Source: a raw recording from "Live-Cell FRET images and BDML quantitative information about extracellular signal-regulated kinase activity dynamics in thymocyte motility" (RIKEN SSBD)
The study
The authors use two-photon time-lapse imaging of T-lineage cells from Lck-EKAREV-NLS mice, which carry a nuclear FRET biosensor for ERK activity, to study ERK and thymocyte motility in lymph node, explanted thymus and thymic slices.

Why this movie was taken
It is one of several overlay recordings of sorted thymocytes with or without the MEK inhibitor U0126; inhibitor and control were filmed on different dates. Here untreated CD8 single-positive thymocytes were seeded onto a living, unlabelled C57BL/6 thymic slice. Region: medulla according to the paper, cortex in the archive title. Green is CFP + FRET, magenta red-channel autofluorescence, blue probably collagen second harmonic (channels inferred). Labelled cells are few, sometimes dim or hard to find: smooth green discs about 5-7 µm across. Most signal is probably host autofluorescence: white or magenta bodies (dendritic cells according to the paper) and green specks or clusters. Colour and brightness do not report ERK activity. Excitation 840 nm; maximum projection of 11 planes 3 µm apart, so cells can enter or leave in depth. Field 170 µm, 0.265 µm per pixel; 40 frames about 30 s apart, 0 to 19.5 min. Contrast is fixed, brightest bodies clipped, drift uncorrected.

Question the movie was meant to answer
How, if at all, do untreated CD8 single-positive thymocytes move within the slice, for comparison with inhibitor-pretreated cells?

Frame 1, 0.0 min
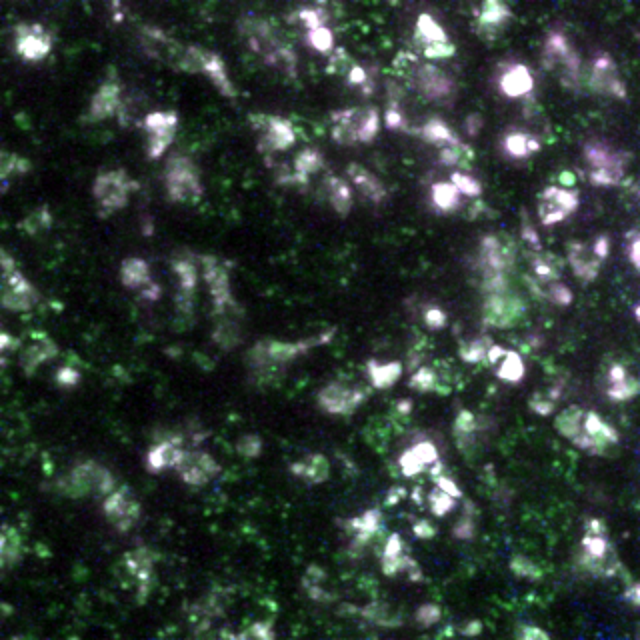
Mature CD8 single-positive thymocytes have been placed on a living thymic slice, where they can crawl into unlabelled host tissue. In the thymus, cells that have passed positive selection typically crawl fast, at about 12-16 µm/min (PMC4528182), by actin-driven amoeboid movement. CCR7 ligands and other chemokines guide them, integrins modulate adhesion, and brief contacts with dendritic and epithelial cells test them for self-reactivity before they leave. T-cell receptor signalling through MEK activates ERK, and the study asks whether ERK activity tunes this motility. The sensor sits in the nucleus, so a labelled spot marks the nucleus the crawling cell carries along, while its cytoplasm and protrusions go unseen.

At the start, host cells dominate. Large, irregular autofluorescent bodies, many granular or with dark vacuole-like holes, fit dendritic cells or macrophages loaded with lysosomal material. The dark spaces between them are probably packed with unlabelled thymocytes and stroma. Two compact discs could be labelled nuclei. The brighter, about 4 µm across beside a vacuolated host cell, also glows in the autofluorescence channel, so it may be a host granule or an ageing cell. A dimmer, slightly larger disc in a dark space near the field edge has almost no such autofluorescence and is the purer match for the sensor. One frame cannot show which of them crawls.

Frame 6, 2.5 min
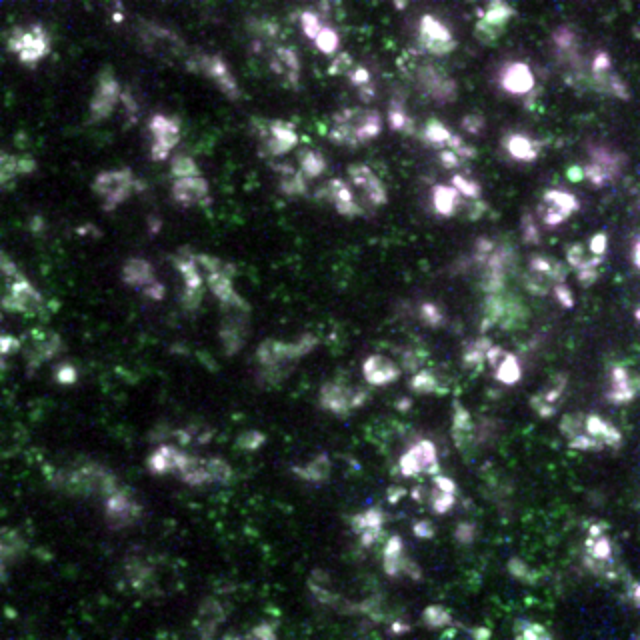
The dim, sensor-like nucleus near the field edge moves and fades. It shifts about 3 µm in 2.5 minutes and loses roughly half its brightness by 2.0 min without changing into a granular host body, so the cell is probably moving in depth as well as sideways. A nucleus that changes depth travels farther than the projection shows.

The brighter disc barely travels. It shifts about 2 µm away from the vacuolated host cell, all within the first 1.5 minutes, then stays put and stays round. If it is a thymocyte, adhesion, lack of chemokine drive, poor entry into the slice or declining health could explain this; its own autofluorescence makes a host body or a dying cell at least as likely. The gap that opens argues against tight arrest on that host cell.

The host phagocytes are active. One near the slice's centre loses the visible tip of its slender process, by retraction or by leaving the imaged depth. Another, a notched wedge at first, becomes a rounded rim around a dark space, probably a vacuole coming into view or membrane remodelling. These changes suggest the slice is alive.

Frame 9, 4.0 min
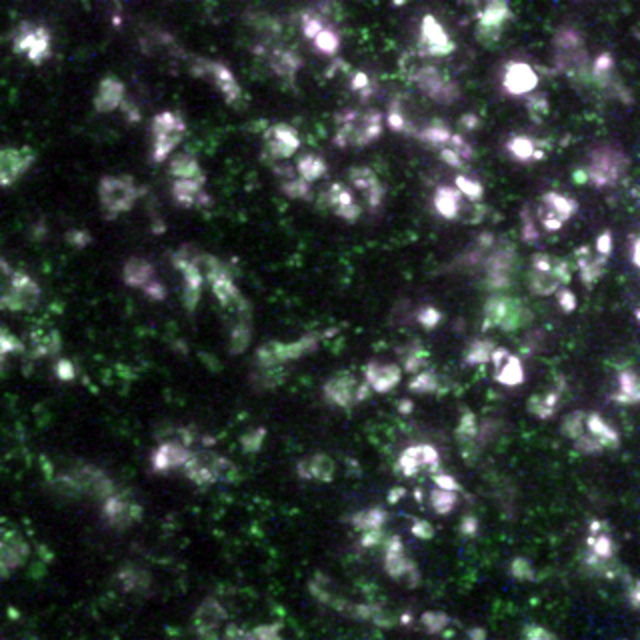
The sensor-like nucleus near the field edge now seems to be crawling. A bright smooth disc stands about 6 µm from its last dim position at 3.0 min, turns, and by 4.0 min has crossed toward the field edge, passing a beaded host process. If this is one cell, it covers about 15 µm of path in 1.5 minutes, close to 10 µm/min, the pace of amoeboid thymocytes in other work, with a net shift of 8-9 µm because of the turn. Its identity across the faint frames is an inference; a second cell rising from depth could account for the first jump. Its sudden return to brightness fits a cell climbing back into the imaged depth.

The brighter disc beside the hazy host cell makes no such move. It creeps about 1 µm once slice drift is allowed for and stays round, which keeps a resting thymocyte and a host body both possible.

Host cells keep remodelling. The elongated cell near the slice's centre shows a slender process reaching about 8 µm farther, mostly after 3.5 min, compatible with probing as in dendritic cells, though depth changes could mimic it. The phagocyte that had formed a rim around a dark space now looks filled in.

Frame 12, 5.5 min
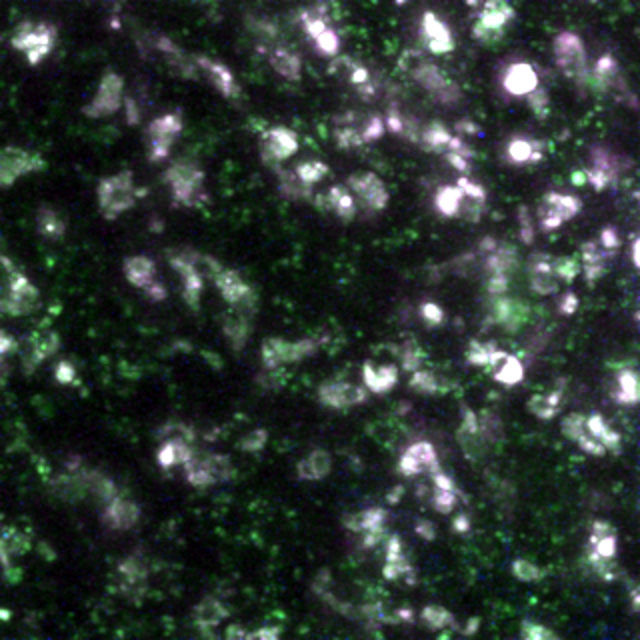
The sensor-like nucleus keeps travelling toward the field edge and reaches the flank of a granular host cluster. It covers about 7 µm in 1.5 minutes, with its longest step just over 4 µm between 4.5 and 5.0 min, then slows beside the cluster. Its brightness rises over the same time, so it is now well inside the imaged depth and its path is easier to trust. A CD8 thymocyte that runs, then slows at a host cell, fits exploratory scanning, but no calcium or ERK readout shows that the contact signals.

The brighter disc is essentially parked. It moves by less than 1 µm and stays round, while the hazy host cell beside it becomes more irregular, with a brighter patch facing it. A retaining contact is possible only if the disc is a thymocyte, which its autofluorescence leaves doubtful.

The elongated cell near the slice's centre shortens at 4.5 min, shows its slender tip again at 5.0 min, and is short by 5.5 min; such flicker fits quick probing or a tip at the limit of the imaged depth. A neighbouring phagocyte changes from a filled body to a cup around a dark notch by 4.5 min and keeps that shape, through ruffling, a vacuole or an engulfed unlabelled cell.

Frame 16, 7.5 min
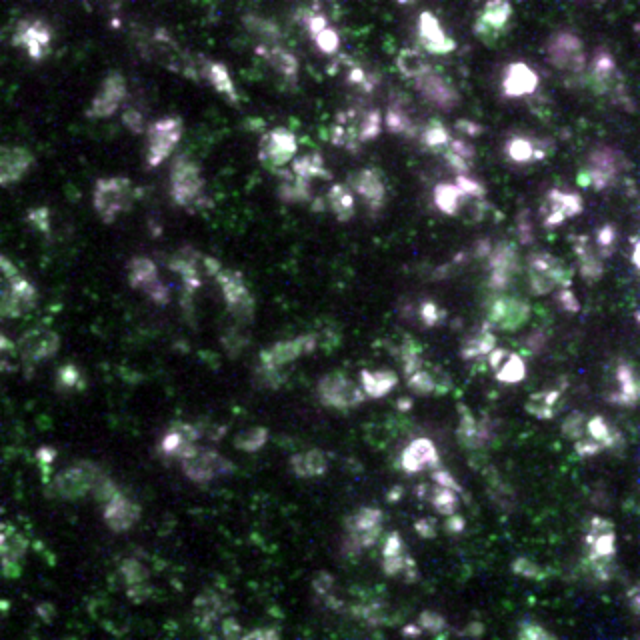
The sensor-like nucleus wanders out and back from the granular host cluster. It moves about 5 µm away by 6.5 min and returns to the cluster's flank by 7.5 min, a path of about 10 µm in 2 minutes with almost no net gain. At about 5 µm/min it is motile but slower than a fast patrol, and the reversal suggests local searching. In other slices, CD8 thymocytes that recognise self-antigen also slow and take more tortuous paths (PMC6525199), but ordinary turning in crowded tissue would look the same.

The brighter disc creeps about 1.5 µm toward the hazy host cell until their signals meet in projection. Slow jostling by unlabelled neighbours explains this as well as adhesion does.

A host body also travels. On the opposite side of the field from the bright disc, a small autofluorescent body brightens beside a long curved host cell at 6.5 min and moves about 6 µm along it by 7.5 min, so a small host cell, or a granule carried within one, is mobile here. The cup-shaped phagocyte keeps its notch through 6.5 min, then widens into a V-shaped wedge, favouring cortical remodelling or a shifting vacuole over a stably held engulfed cell.

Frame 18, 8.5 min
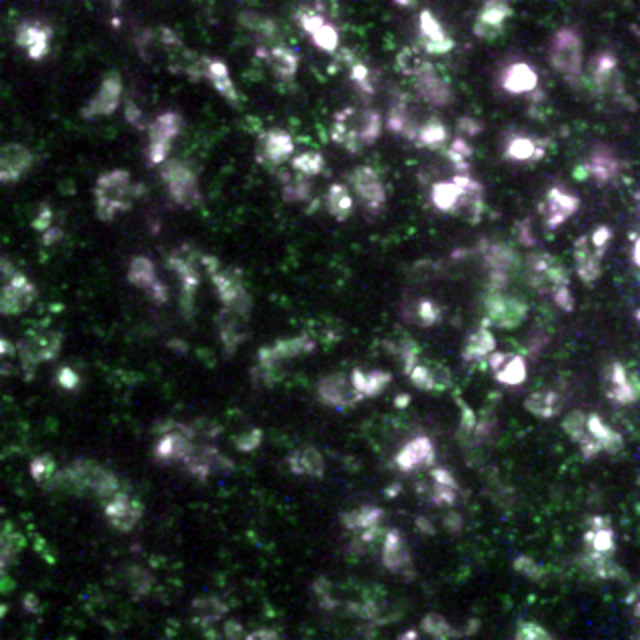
The sensor-like nucleus leaves the granular host cluster along the field edge. It moves about 4-5 µm in 1 minute and is partly cut off by the border at 8.0-8.5 min, so its true path may be longer. It keeps moving without a lasting stop at the cluster, which suggests a brief contact rather than arrest.

The brighter disc jitters locally. It shifts about 1.5 µm toward the hazy host cell by 8.0 min, then about as far back, while bright neighbours move much less; the net change is also only about 1.5 µm. That weakens the idea of a steady approach. Weak pushes from a resting cell, or jostling by unlabelled cells, fit better.

The small autofluorescent body that had slid along the curved host cell rounds its end and travels about another 4 µm, so its movement is sustained. Elsewhere, a diffuse host cell sharpens by 8.0 min into a slim body with a thin process pointing toward a neighbouring phagocyte, probably a dendritic or stromal projection, either forming or turning into the imaged depth. Two small round bodies below a bright phagocyte dim together after 8.0 min, which favours movement out of depth over two simultaneous deaths.

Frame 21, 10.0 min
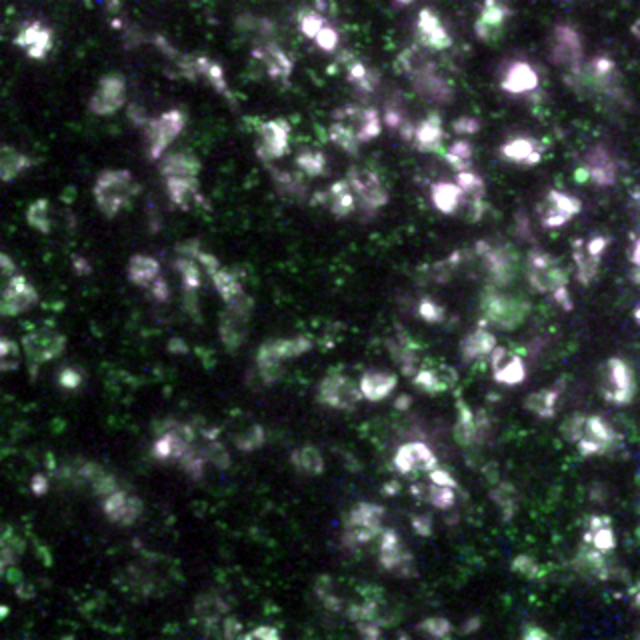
The sensor-like nucleus returns fully into the field and turns back toward the granular host cluster. It covers about 6 µm of path in 1.5 minutes, near 4 µm/min, with a net shift of about 3 µm. At 9.0 min a small ring-like autofluorescent body, itself on the move, lies against it in projection and stays close through 10.0 min. This may be a passing encounter with a small phagocyte or a vacuolated cell, although overlap in depth is possible.

The brighter disc has parked again. It shifts by less than about 1 µm in 1.5 minutes, hardly more than its bright neighbours, and looks sharper from 9.5 min, probably because it settled better within the imaged depth.

The small autofluorescent body that left the curved host cell travels on through the dark space for about another 5 µm. Host phagocytes reshape as well. One bright cell shows a dark cleft again at 9.0 min, and another changes from a filled body to an arch by 10.0 min; vacuole movement or membrane folding could do this. The earlier cup-turned-wedge cell rounds into a compact oval by 10.0 min. A granular cell shows a longer beaded process from 9.5 min, either extending or tilting into the imaged depth.

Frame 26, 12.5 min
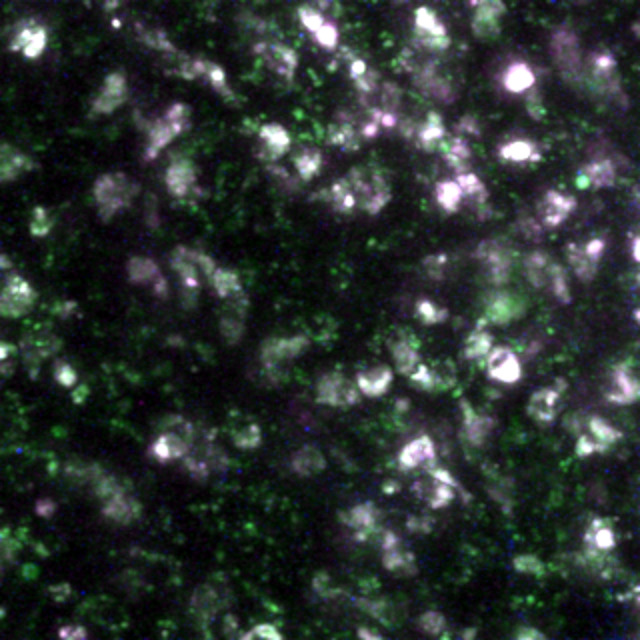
The sensor-like nucleus slows but keeps exploring. It moves about 4-5 µm away from the field edge into the dark space, mostly after 11.0 min, and pauses at 12.5 min, averaging about 2 µm/min. It is slightly drawn out at 10.5 min, about 5.4 by 4 µm, then round again, a small change that could be a brief squeeze or noise. The ring-like autofluorescent body separates from it, so that contact, if real, was short. Slower, less persistent crawling could reflect adhesion, weak chemokine drive or crowding.

The brighter disc takes one small step and then parks. It moves almost 2 µm along the hazy host cell within 30 seconds after 10.0 min, while bright neighbours hold still, then shifts by less than about 0.5 µm. A push from an unlabelled neighbour could do this as easily as the disc's own movement. The hazy host cell draws into a more compact body beside it.

The travelling autofluorescent body goes about another 6 µm and dims at 12.5 min, probably by leaving the imaged depth. The host phagocyte that had rounded up reopens into a cup by 11.5 min, so its shape changes are reversible. Another cell keeps its dark cleft, more like a stable vacuole or enclosed cell.

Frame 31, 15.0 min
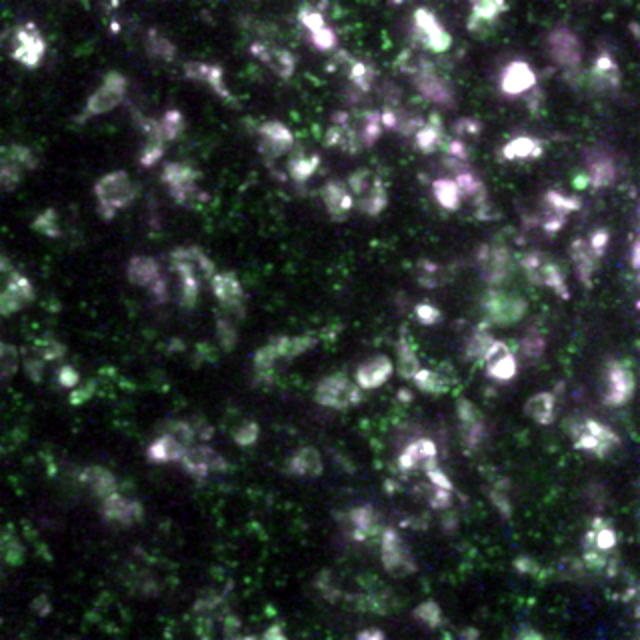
The sensor-like nucleus doubles back to the granular host cluster. It moves about 3 µm toward the field edge by 13.0 min, then creeps along, and by 14.5-15.0 min it lies against the cluster, still recognisable as a smooth disc. The net return is between 5 and 6 µm. This second visit to the same host cluster suggests local patrol or a loose attraction to it, perhaps adhesion or chemokine held on its surface, rather than directed migration through the slice. Overlap in projection does not prove contact.

The brighter disc stays parked: it remains compact and round beside the hazy host cell and moves by less than about 1 µm in 2.5 minutes. Tethering or poor health would fit a thymocyte, and a host body would fit too; the neighbours' remodelling argues against a dead slice.

The travelling autofluorescent body fades out in the dark space by 13.5-14.0 min, probably by sinking out of the imaged depth. The repeatedly remodelling phagocyte closes its cup into an oval by 14.0 min and keeps that form, while another opens into an arch, consistent with cortical or vacuole movement. A third host cell shows a tapering tail after 14.0 min, either extended or newly in depth.

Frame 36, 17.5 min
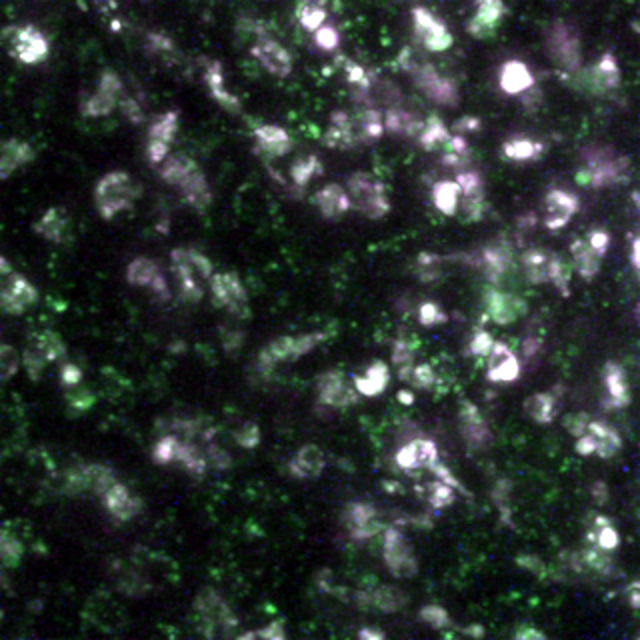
The sensor-like nucleus lingers at the granular host cluster. It merges with the cluster's signal around 16.0-16.5 min and shows again as a smooth disc on its flank at 17.0-17.5 min, with little net movement. After earlier steps of several micrometres, this is its longest stay, compatible with a looser or firmer hold by an antigen-presenting cell. In other slices, antigen recognition slows CD8 thymocytes (PMC6525199), but nothing here reports signalling, and the overlap may lie in depth.

The brighter disc remains tied to one spot, shifting only about 1 µm. The hazy host cell spreads wider beside it until their signals meet, so the host cell moves at least as much as the disc does. Slight dimming at 17.5 min could be a small depth change.

The host network keeps moving. The repeatedly remodelling phagocyte brightens from 16.0 min and reopens a notch by 17.5 min, further evidence of reversible cortical or vacuole movement. The vacuolated cell near the bright disc curls from an irregular body into a rim around a dark centre by 16.0 min and largely keeps it. A slender process, roughly 15 µm long, becomes clear between two host cells from 16.5 min, probably a dendritic or stromal projection extending or entering depth.

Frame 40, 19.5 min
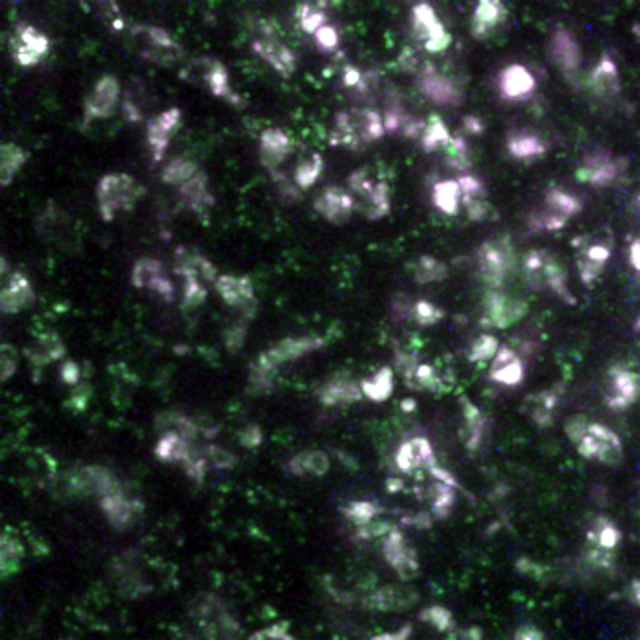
The sensor-like nucleus ends the movie still beside the granular host cluster. It shifts around the cluster's flank by about 2 µm net and stands out again as a smooth disc at 19.0-19.5 min, so it has dwelt there for about 5 minutes without leaving. A tether to host cells, a local chemokine source or waning health could each hold it.

The brighter disc also ends confined, having moved about 1.5 µm in 2 minutes beside the hazy host cell. It brightens at 18.0 min and dims by 19.0 min, and neighbouring host cells soften at 19.5 min, so small depth changes probably explain this.

Host cells keep reshaping. The slender process between two cells fades from 19.0 min and is nearly gone by 19.5 min, by retraction or by leaving the imaged depth. The cell that had curled around a dark centre opens toward a wedge by 19.5 min, partly perhaps through the same depth change. Below it, another cell's tapering tail becomes longer and clearer.

Overall, the better thymocyte candidate searches locally, with an early fast stretch, several reversals and a late dwell, whereas the bright parked disc may not be a thymocyte at all. One likely cell cannot set the baseline for the MEK comparison, and ERK activity was not measured here.

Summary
CD8 thymocytes that have been positively selected normally crawl fast by actin-driven movement, guided by chemokines and sampling dendritic cells. Here the best candidate is a smooth nucleus near the field edge with almost no autofluorescence of its own. It is dim and partly out of depth until 2.5 min, crosses toward the edge in a fast stretch at 2.5-5.0 min, and reaches a granular host cluster. It then wanders out and back (6.0-7.5 min), skirts the field border (8.0-9.0 min), moves about 4-5 µm into the field by 12.5 min, doubles back, and dwells at the cluster from about 14.5 to 19.5 min.

A brighter, smaller disc beside a hazy host cell shifts only about 4 µm in all, with one step of almost 2 µm just after 10.0 min. It carries strong autofluorescence, so it may be a host body or a dying cell rather than a labelled thymocyte.

The autofluorescent host cells, probably dendritic cells or macrophages, mostly hold their places while reshaping: processes lengthen and shorten, and cups open and close. One small autofluorescent body travels about 17 µm from 6.5 to 14.0 min. The slice therefore appears alive, although depth changes may mimic some remodelling.

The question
The movie answers the question partly. The better candidate is motile but confined: about 4 µm/min on average, close to 10 µm/min at 2.5-4.0 min if one cell made that stretch, and ending 19 µm from its start after several reversals. Selected thymocytes in other work reach about 12-16 µm/min (PMC4528182). The frames at 4.0, 6.5, 8.5, 12.5 and 15.0 min show its turns. The bright disc averages about 1 µm/min between frames, part of it measuring error, and should not be counted as the baseline.

One likely nucleus cannot represent the population, and fast cells may cross the thin volume unnoticed. In one inhibitor-pretreated recording, three nuclei each appeared to cover 18-25 µm in about 3-4 min, but so few cells, filmed on another date, cannot establish an effect of ERK.

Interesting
1. The likely thymocyte visits the same granular host cluster twice (5.5-7.5 and 14.5-19.5 min) and slows there the second time. This suggests a loose hold or a local guidance cue. Confidence is low, since depth overlap or crowding could look similar. A membrane label, a calcium readout, and blocking LFA-1 or MHC class I would test whether adhesion or antigen recognition holds it.

2. A phagocyte near the centre repeatedly changes between wedge, cup and oval (5.5, 8.5, 15.0, 19.5 min) without leaving its place. It may be ruffling, moving vacuoles or sampling unlabelled thymocytes. I am fairly confident the outline changes, but unsure why. Membrane and lysosome labels and finer depth sampling would separate these.

3. The elongated host cell near the centre has a long process at 0.0 min, a short one at 5.5 min, and a long, slender form again at 19.5 min. This suggests repeated probing by a stationary cell, perhaps a dendritic cell. Confidence is moderate because tilt could contribute. A CD11c reporter imaged in three dimensions, with and without actin inhibition, would test it.

